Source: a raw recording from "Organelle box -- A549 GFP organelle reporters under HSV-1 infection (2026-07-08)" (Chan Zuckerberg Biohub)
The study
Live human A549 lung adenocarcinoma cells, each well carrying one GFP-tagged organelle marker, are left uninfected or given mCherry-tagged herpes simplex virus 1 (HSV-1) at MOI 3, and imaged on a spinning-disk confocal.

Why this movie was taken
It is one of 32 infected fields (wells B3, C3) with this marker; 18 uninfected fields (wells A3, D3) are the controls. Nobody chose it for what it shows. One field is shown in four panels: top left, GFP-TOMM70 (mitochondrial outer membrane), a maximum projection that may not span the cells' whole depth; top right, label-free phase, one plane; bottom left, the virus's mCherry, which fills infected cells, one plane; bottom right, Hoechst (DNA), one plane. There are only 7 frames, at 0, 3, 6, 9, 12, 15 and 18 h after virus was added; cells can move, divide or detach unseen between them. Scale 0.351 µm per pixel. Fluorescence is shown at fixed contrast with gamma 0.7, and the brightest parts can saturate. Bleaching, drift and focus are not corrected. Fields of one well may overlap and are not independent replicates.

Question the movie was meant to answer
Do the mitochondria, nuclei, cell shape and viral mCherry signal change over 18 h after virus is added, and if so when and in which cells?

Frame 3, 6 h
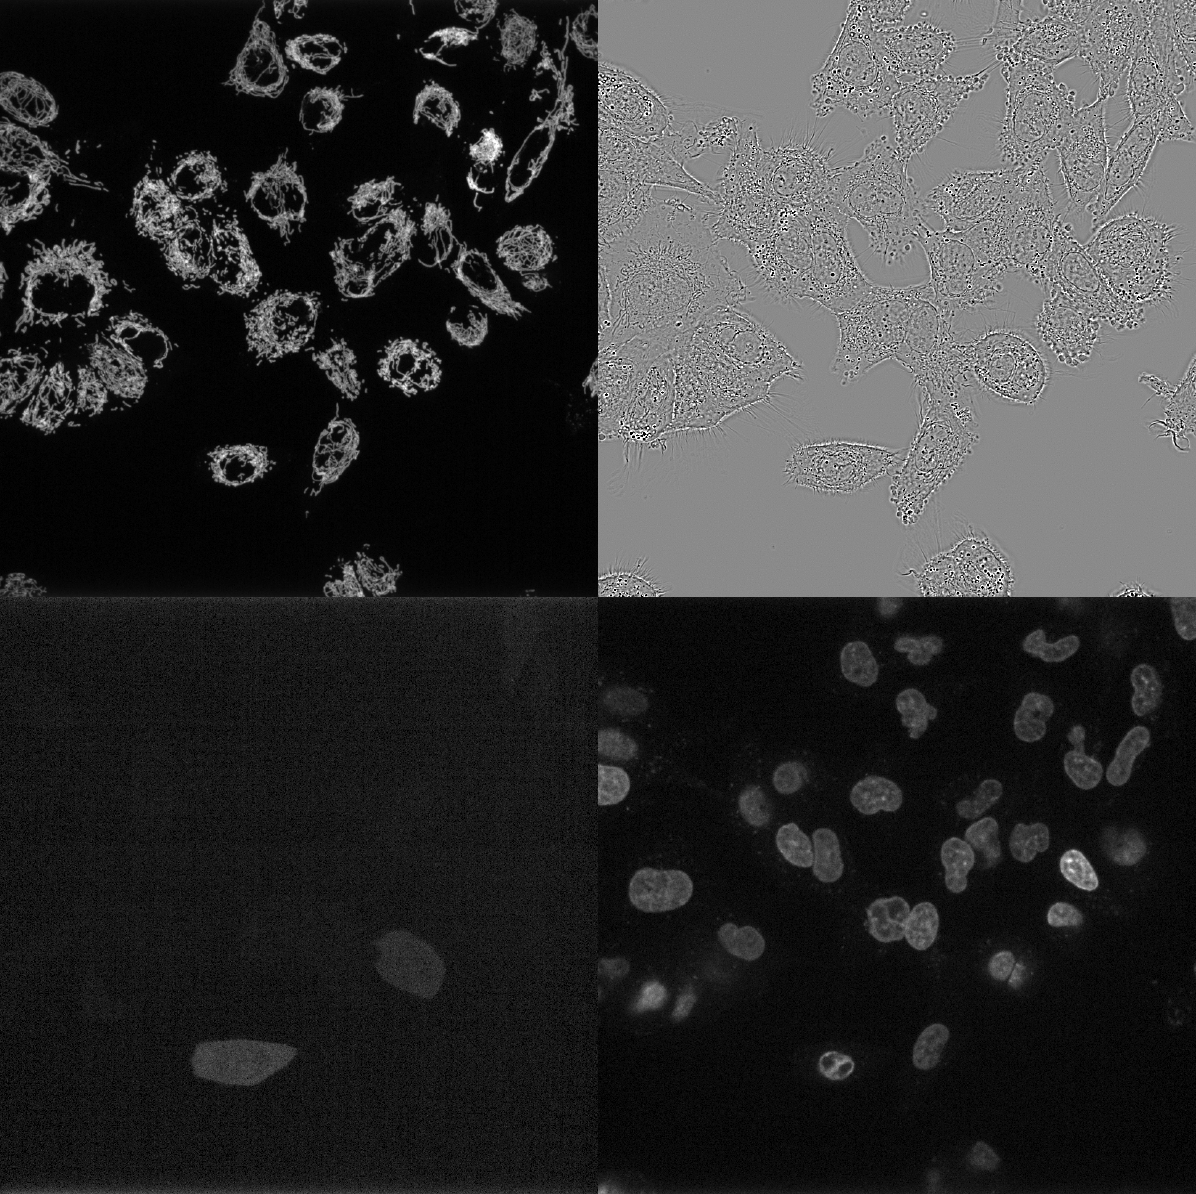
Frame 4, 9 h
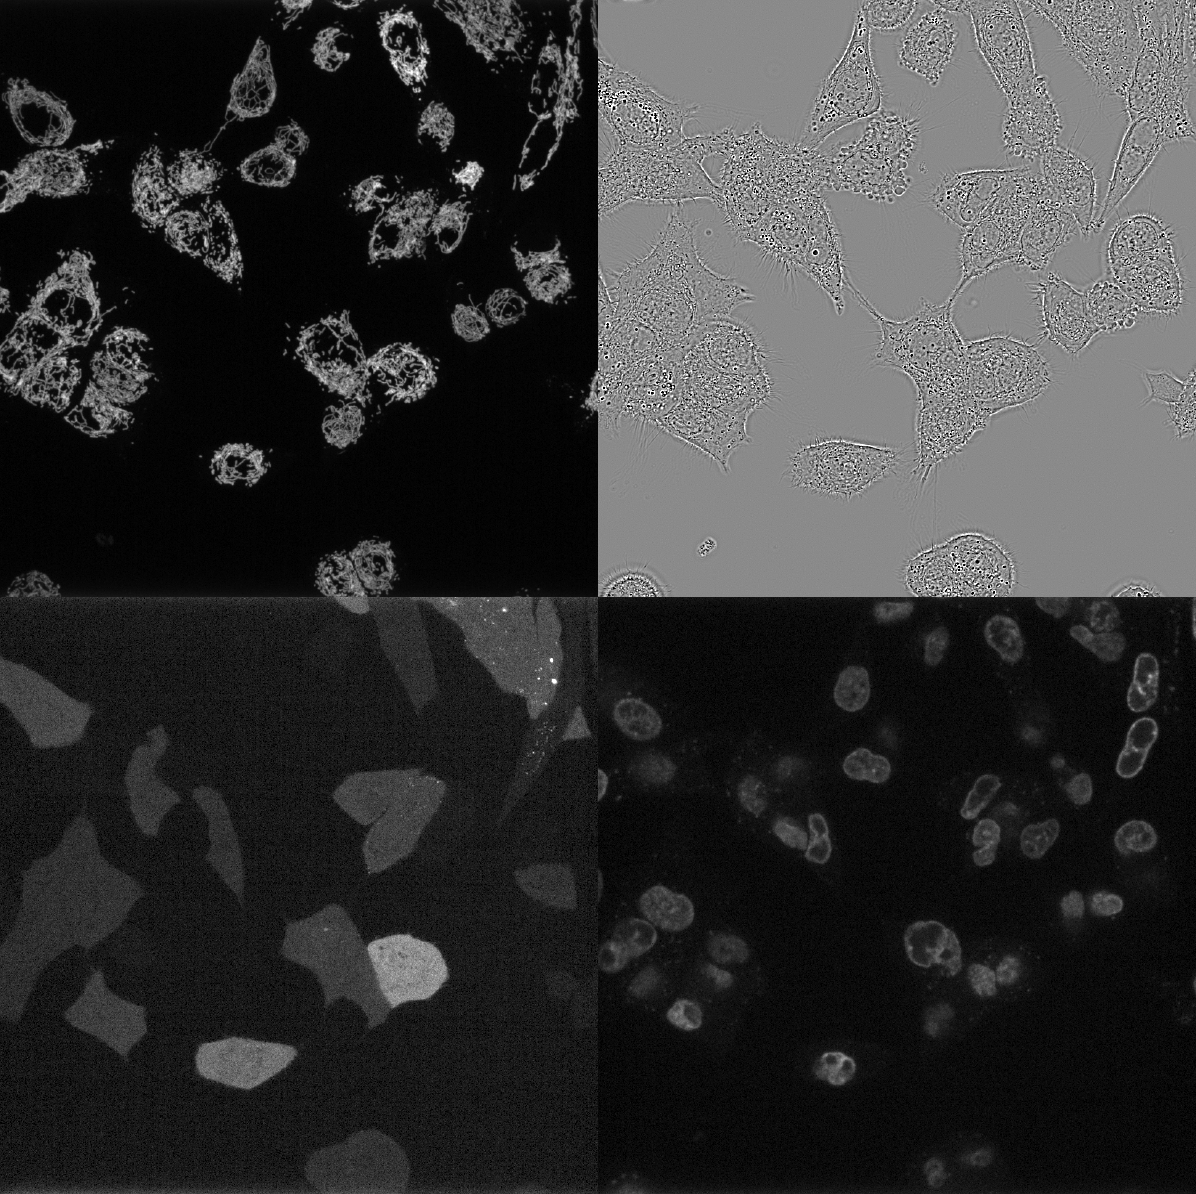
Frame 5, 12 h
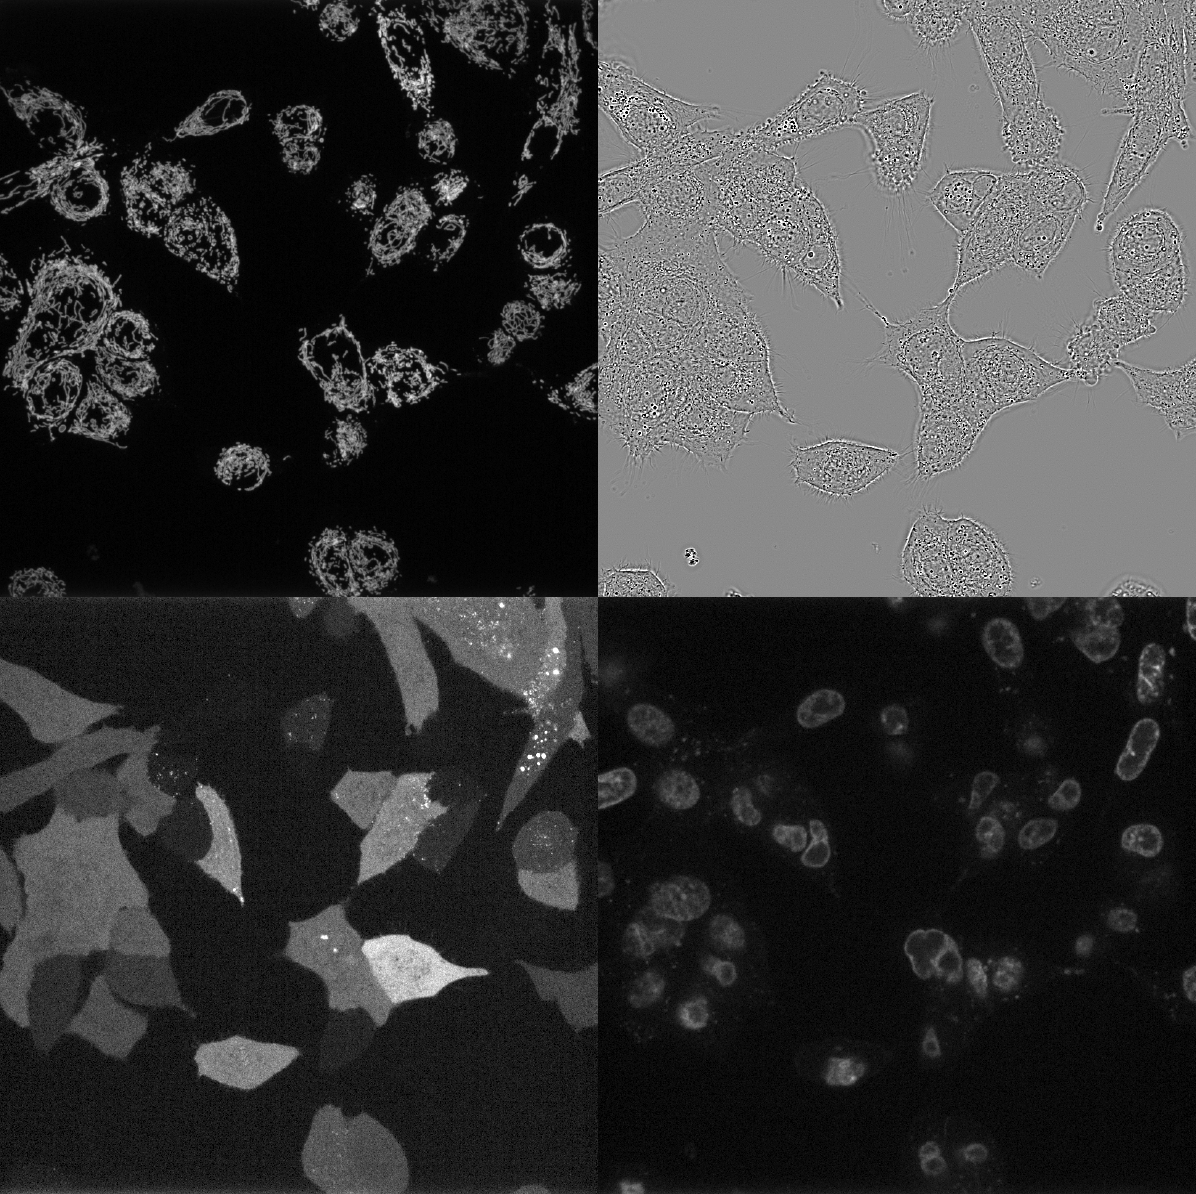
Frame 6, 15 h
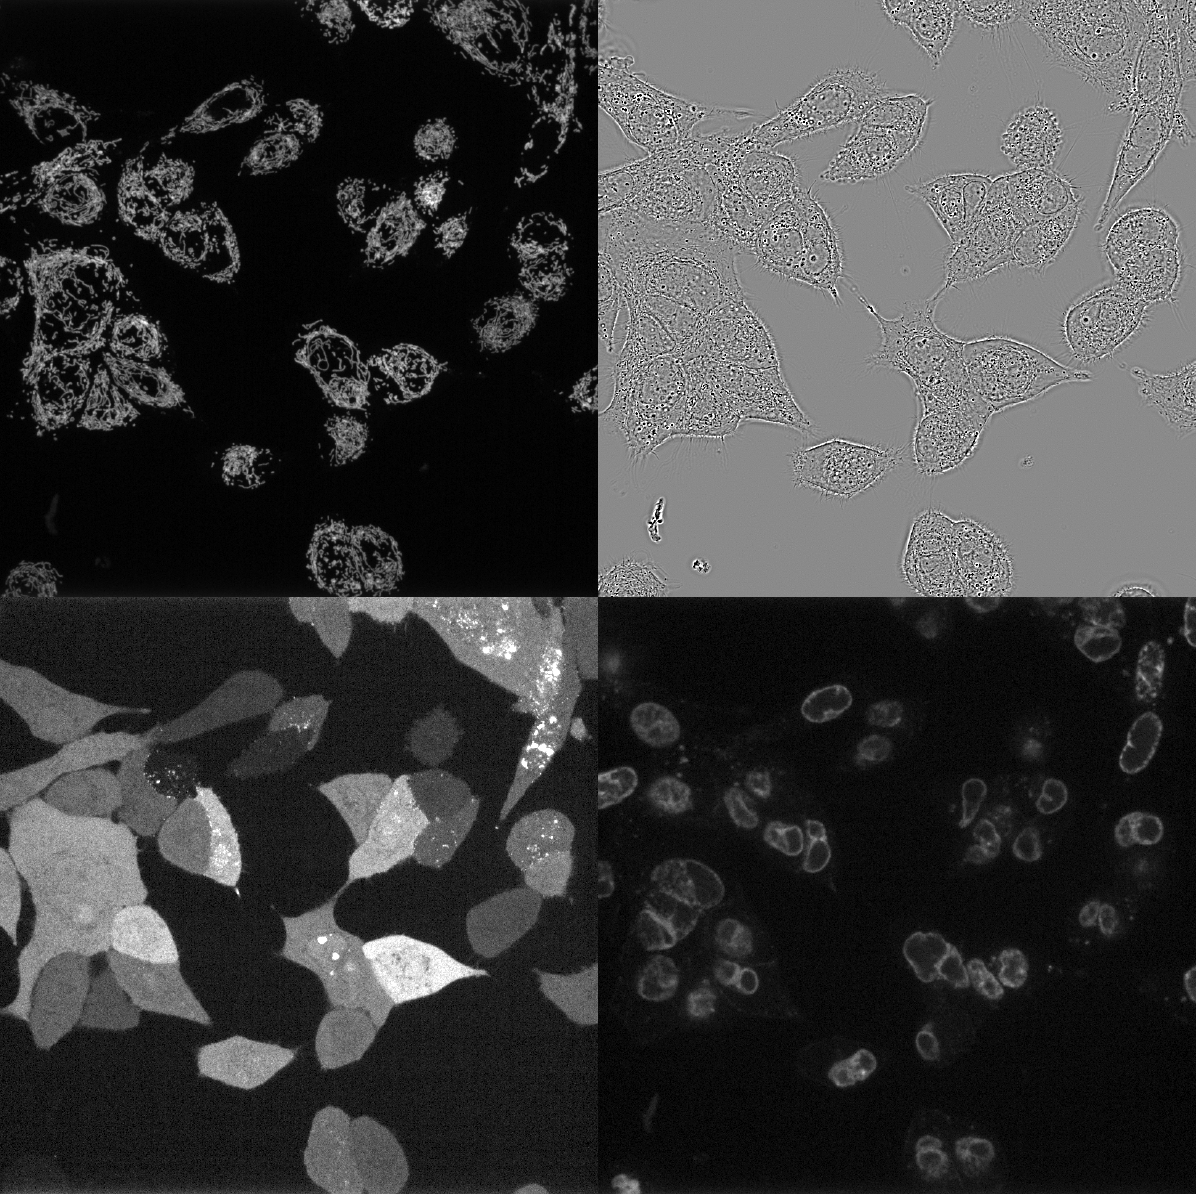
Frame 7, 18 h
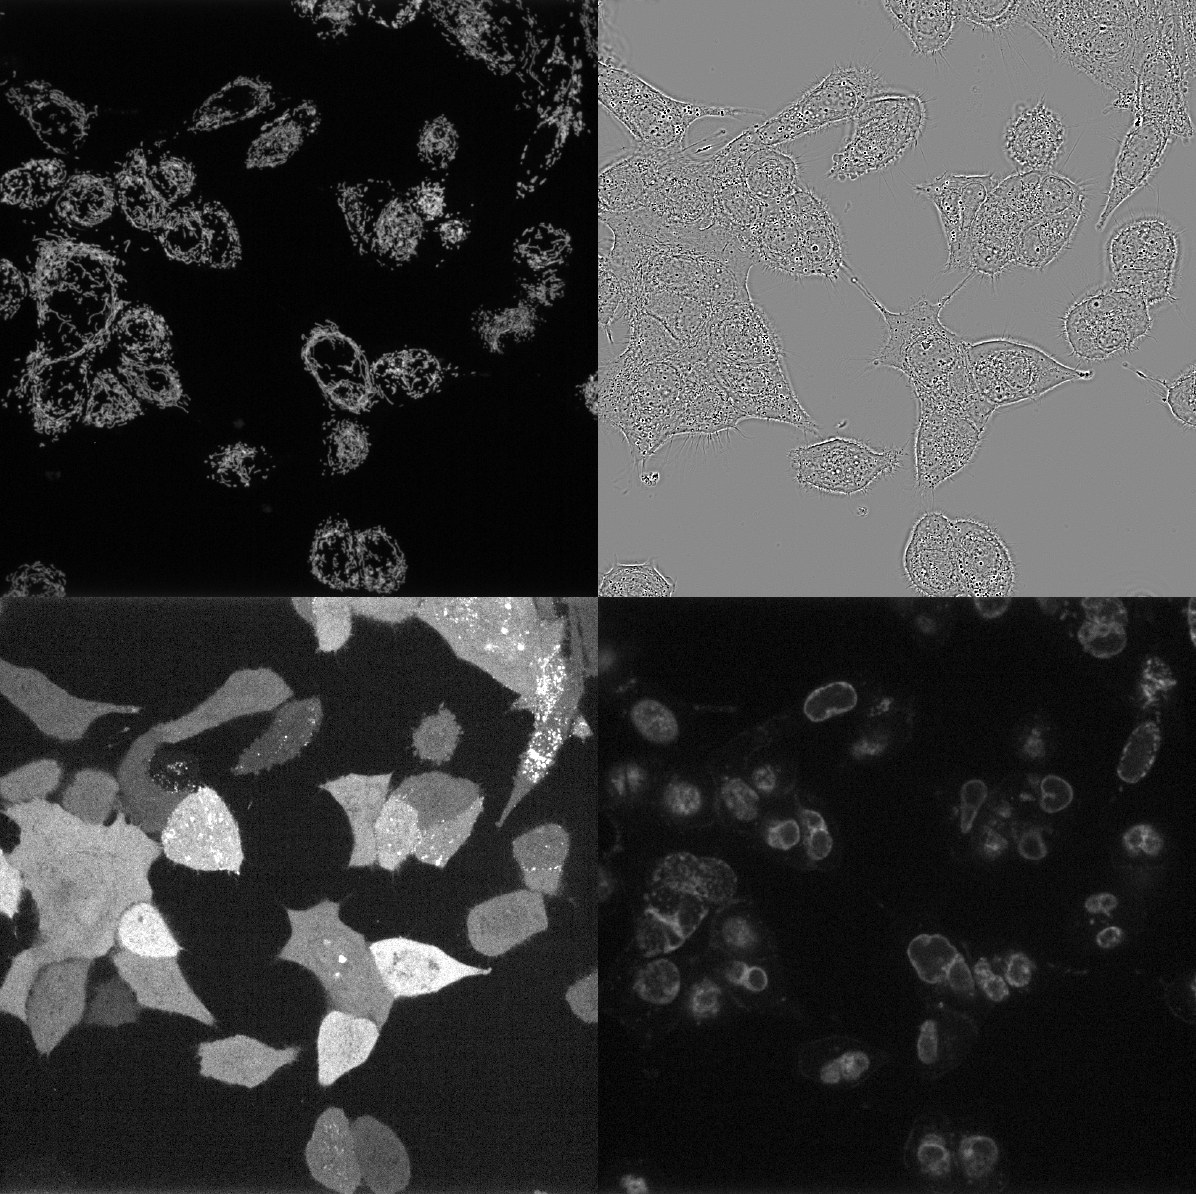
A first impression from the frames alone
A blebbing pair recovers smooth edges, then equalises its mCherry at a level between the two earlier ones. Frames: at 15 h the pair has a roughly fourfold mCherry step across a dividing line. At 18 h the line is gone and one level remains, just below the former bright partner and well above the dim one. Inference: an intermediate level is what mixing predicts, and independent expression should not lower the brighter partner while most late starters rise. Both cells had blebbed while mCherry-negative and then respread, so transient contractility may precede fusion. One plane cannot exclude a shift in overlap.

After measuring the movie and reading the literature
Two herpes-infected cells probably fuse and share contents
Two touching herpes-infected cells with a roughly four-fold difference in viral red signal at 15 hours share almost one in-between level at 18 hours, most simply because they fused, although overlap in a single image plane was not tested.

What is not tested comes first. No 3D stack of mCherry, tag-transfer assay or fast imaging is available, and a phase-border measurement failed: it did not pick out borders known to persist, and gave no loss of the focal border (17.5 at 15 h, 22.8 at 18 h). Fusion is therefore inferred.

What is seen: two A549 cells at the top of the island contract and bleb at 9 h with no detectable viral mCherry. At 15 h they touch, with a sharp step of 175 against 49 and bright puncta along it. At 18 h the step is nearly gone: it explains 19% of variance instead of 84%, and samples beside the old border read 133 and 143. A gentle rise from 135 to 175 remains. Edges became smooth only at the top; blebs persist at the lower left.

Fusion remains the best explanation. Combining growth measured at 14 other sites independently gives this evenness in 5 of 196 combinations, or up to 4.8% if growth is matched to starting level. Of nine contacts with at least a two-fold step at 15 h, three fell to 1.15 or less: this one, another here (242/511 to 588/668) and one in C_3_7 (197/627 to 507/516). Five stayed at 2.3 or more and one was mis-sampled. These contacts were hand-picked, and all three cases lie in well C3; neither B3 field gave a clear one.

Several measurements weaken it. Late-starting neighbours rose 2.75-fold, which alone would bring the dim cell to about 135, its observed level, so the argument from an intermediate level is not decisive. The volume test passes (mean 99, observed 150) but would pass for a wide range. The second main-movie pair ended above the earlier border level of both partners, and chance gives its evenness in 9-15%. The upper nucleus changes appearance, leaving lifting or overlap open. Mitochondria remain in two patches.

The blebbing link is poorly supported: one of three evening-out pairs had blebbed; the other two had not in the frames viewed. I claim nothing beyond these pairs.

No paper accompanies the data and the record mentions no fusion or viral strain. The nearest paper, PMC5962101, calls fusion rare in ordinary HSV-1 infection and describes syncytia under drug or mutation, with a preference for infected partners. Virus-induced blebbing and respreading is described for vaccinia in PMC5425256. What is left as new is only a live record of unequal reporter becoming even in A549: a new case of a known kind.

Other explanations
1. Overlap/focus change, or the upper partner lifting while the lower cell spreads into its place, ~15%. FOR: single plane; the upper Hoechst body goes from round to fragmentary and dim; pair area fell ~16%. AGAINST: no stacking edge in the region, and sparse TOMM70 and DNA persist at the upper position. Untested without 3D. 2. Independent expression converging by chance, ~11%. FOR: two late starters rose 2.75x (93->257, 102->281), which would take 49 to ~135, just what the former dim half shows (135-140), and several cells plateau or dim (389->385, 230->161), so the first reader's argument that the brighter cell should not fall is unsafe. For the second main-movie pair, chance is 9-15%, so it is weak support on its own. AGAINST: 2.6-4.8% for the focal pair and 4-8% for C_3_7. 3. Cytoplasmic bridge or failed division, ~1%: partners came from separate positions at 6 h. Saturation, splicing and display scaling are excluded by level and by neighbouring steps that persist.

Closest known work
Nearest, PMC5962101 (opened, passages read): HSV-1 syncytia with salubrinal or syn mutants; says cell fusion rarely occurs in ordinary HSV-1 infection, and drug-induced fusion rose with MOI, suggesting infected cells prefer infected partners. Same: HSV-1, MOI up to 3, infected-infected fusion, 12-18 h. Differs: fixed cells or flow cytometry, Vero/BHK mainly, drug or mutant, no reporter equalisation. PMC10892784 (opened, passages read): gB of syncytial strain ANG drives fusion in a transfected assay, not in live infected pairs. PMC5425256 (opened, passages read): vaccinia contraction and blebbing peak at 3 h 40 min then cells respread; different virus, no fusion link. PMC5671993 (not opened, abstract only): HSV-1 expression onset varies by more than 3 h between cells. Left as new: only the live, unequal-to-even reporter record in A549; the mechanism is known.

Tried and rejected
Thresholding the pair at 15/18 h merged everything; replaced by seeded watershed, checked by eye. Step-versus-plane fit validated on the bottom pair (step R2 0.68->0.70, ratio 1.34->1.52) and a lone cell (R2 0.08). Phase-border scan rejected as a test: persistent control borders score 10.9-13.3 against background maxima of 11.1-18.2, and the focal place scores 22.8 at 18 h. My earlier visual statement that the phase line vanished is therefore withdrawn as evidence. The contact survey is hand-picked, after the collapses had been seen, so 3 of 9 is not a rate. Background 38-50 leaves the residual ratio at 0.85-0.87. Uninfected A_3_7, 9-18 h, showed mitotic rounding and no comparable whole-cell blebbing (one field). A second blebbed pair became one smooth outline with two nuclei and uniform mCherry by 15 h, but it never had a step, so it is not counted. Raw-data handling: mCherry is a single slice, not a projection, so projection cannot have made the evenness, but out-of-plane overlap could; TOMM70 is a projection and cannot show a border; down-sizing would blur a few pixels, not a ~100 px region.

